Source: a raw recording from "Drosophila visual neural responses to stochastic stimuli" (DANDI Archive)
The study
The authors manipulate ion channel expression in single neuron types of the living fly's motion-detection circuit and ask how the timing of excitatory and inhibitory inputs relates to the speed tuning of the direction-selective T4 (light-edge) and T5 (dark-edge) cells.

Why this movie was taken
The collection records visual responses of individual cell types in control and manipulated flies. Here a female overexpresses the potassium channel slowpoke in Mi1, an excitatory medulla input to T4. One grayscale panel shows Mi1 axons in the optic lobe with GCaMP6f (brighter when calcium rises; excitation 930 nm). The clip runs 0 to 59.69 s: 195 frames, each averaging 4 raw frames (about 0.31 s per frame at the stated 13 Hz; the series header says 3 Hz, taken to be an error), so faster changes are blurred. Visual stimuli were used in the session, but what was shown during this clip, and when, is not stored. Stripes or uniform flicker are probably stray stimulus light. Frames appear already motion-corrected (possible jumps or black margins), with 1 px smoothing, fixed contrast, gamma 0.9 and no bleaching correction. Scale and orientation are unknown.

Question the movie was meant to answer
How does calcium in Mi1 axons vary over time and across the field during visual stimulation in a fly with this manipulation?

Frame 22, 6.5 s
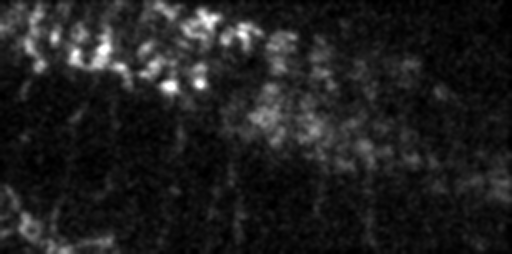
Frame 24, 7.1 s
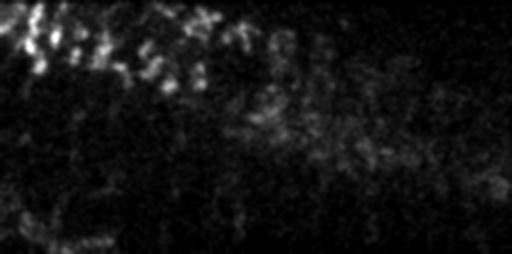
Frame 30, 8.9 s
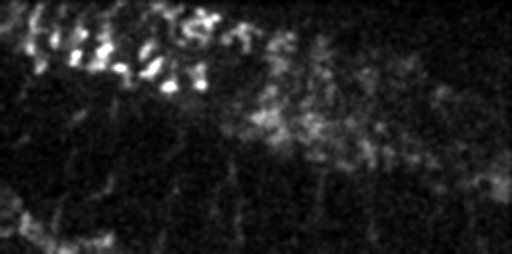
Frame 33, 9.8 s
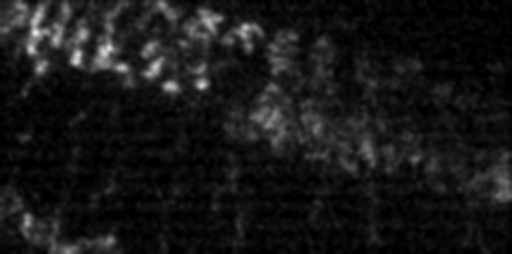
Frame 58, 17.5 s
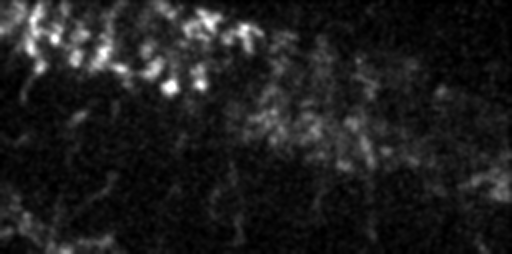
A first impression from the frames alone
Outermost Mi1 columns change opposite to the main group when the light steps. Seen: when the background glow rises (8.9, 36.6, 48.9, 58.8 s), the main boutons brighten while the outermost edge boutons dim. When the glow falls (7.1, 37.5, 50.2 s) the edge boutons brighten or hold while the main group dims. Established: Mi1 is an ON cell with an antagonistic surround. Inference: the edge columns may lie where inhibition from their surround outweighs centre drive, for example off the stimulated region, or may view an oppositely changing part of the display. Focus tilt is a partial rival because edge outlines sometimes change (46.8, 48.6 s). At 7.1 and 8.9 s most outlines persist, and summary checks did not find movement locked to the light.

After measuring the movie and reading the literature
Edge Mi1 columns dim when background light rises
In one fly, a small patch of light-detecting nerve endings at the edge of the picture dims about a third of a second after background light rises and brightens after it falls, while most neighbours brighten when light rises; why is untested, though those edge cells may look where the stimulus reaches only their inhibitory surround.

The test that would settle the cause, mapping where each column looks or reading the stimulus log, cannot be run on these data. What follows is a confirmed pattern in one fly with an inferred explanation.

Mi1 is an ON cell (PMC13211874). Using the darkest pixels as a stand-in for stray display light, I asked which spots follow that glow one frame (0.31 s) later. In the left patch 8 of 8 spots are negative, 7 past a family-wise threshold; of 66 spots further right 65 are positive, 50 past threshold, and 1 is clearly negative. Spots are not cells; the patch spans only a few columns. After high glow the patch falls in 19 of 22 frames; after low glow it rises in 21 of 23. The changes average -13% and +16%.

The reader's wording is too broad. Edge and main columns are not generally opposed: their signs differ in 48% of all frames, which is chance, and after low glow the main group falls in only 14 of 23. The opposition belongs to large glow changes, which explain about 40% of the patch's fast variance. All 7 times named in the reader's reason show it, but they were chosen by eye; 22.5 s does not.

Artefacts: the movie averages four raw frames and was motion-corrected, smoothed and clipped. Averaging cannot invert a sign in one patch, though it makes the delay coarse; clipping of dark pixels (12% at zero) distorts the glow's size, not its sign. The clip is one 60 s excerpt of a longer recording, so another block might look different. The unsubtracted trace gives -0.52, the stillest frames -0.58, and heavy pattern and shift regression -0.43. Two findings point the other way: sideways shift (-0.26) and one pattern component (-0.33) follow the glow, so tilt is unlikely but not excluded without a red marker.

The preferred cause is that these columns look beyond the lit display, so only their surround is driven (about 50%). An oppositely changing display region is nearly as good (about 30%).

None of five other movies has such a patch; four borderline negative spots occur in two of them. The positive control is clear at lag 1 in only two, so absence is weak evidence, but 0 of 2 other slowpoke flies gives no support for a channel effect.

The source paper could not be read. The nearest opened result is in Tm9, where inverted full-field responses are put down to receptive fields outside the screen (PMC8371135). Left as new are only the cell type and the contiguous patch. The practical value is a warning to sort columns by receptive-field position before averaging.

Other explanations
1) Display content changing oppositely or patterned in space (untestable, no stimulus log): for, groups of neighbouring columns share fast signals, also after the glow is removed, and columns in rec_15982349 are active independently; against, nearly all other spots are ON-like (65 of 66) and no ordered column-to-column progression was found. About 30%.
2) Focus tilt or motion locked to light (a red marker test cannot be run; nearest tests run): for, horizontal shift follows the glow weakly (-0.26 at lag 1), and one of the edge patch's intensity-normalised pattern components follows it at -0.33; against, correlation is -0.58 in the 48 stillest frame pairs, -0.52 after shifts and outline match are regressed out, and -0.43 after 12 pattern components plus shifts that absorb 41% of edge variance. A true difference among edge boutons would also alter the pattern. About 10%.
3) Stray light added, over-subtraction or detector sag: for, over-subtraction makes small zero-lag negatives in dark areas (a check map); against, the trace with no subtraction and no high-pass gives -0.52 at lag 1 (-0.19 at lag 0), and glow taken from top right, bottom or left dark areas gives -0.36, -0.54, -0.45. Under 5%.
4) Glow is scattered GCaMP light: for, far-right and bottom-left labelled areas peak at zero lag; against, partial correlation controlling for main and diffuse columns is -0.46. About 4%.
5) Slowpoke effect: not supported, 0 of 2 other slowpoke flies. About 2%.

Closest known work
Nearest: PMC8371135 (opened at passages). Fig. 7 caption: a few Tm9 cells decrease calcium to full-field OFF, 'likely because their receptive fields are positioned outside the boundaries of the screen', citing Fisher et al. 2015 (Curr Biol, not opened). Same: sign-inverted light response in a minority of columnar terminals, attributed to screen position. Differs: Tm9, OFF pathway, known full-field flashes. What is left as new: the cell type (Mi1) and a contiguous patch with a sharp border, in one fly.
PMC13211874 (opened at passages): Mi1 axon terminals give ON responses to full-field flashes and a fast ON/slow OFF receptive field; cites Arenz 2017 (not opened) for surround organization. No inverted Mi1 response in passages read.
PMC10256145 (opened at passages): cells chosen with centres far from the screen border so the surround could be shown; about contrast normalization, not inversion.

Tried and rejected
Mirror-image claim against the main group: rejected (same-frame correlation about 0 raw, a check, and -0.23 high-passed; opposite sign in 48% of frames). Travelling stimulus: no ordered lags, although the diffuse columns correlate positively with the edge patch 3-5 frames later (+0.2 to +0.35), unexplained. Motion, outline and pattern covariates, still-frame subset, unsubtracted traces and other glow regions: effect weakened at most to -0.43 and -0.36. Small negative fractions in rec_15983339 (lag 1, 2%) and rec_15983004 (lag 2, 2%) slightly exceeded the pixel null but formed no patch. The earlier statement that rec_15983004 gave a clear positive control is withdrawn: only 2 of 46 spots pass at lag 1. rec_15982349's dark signal drifts (autocorrelation 0.77), so its map is unreliable.

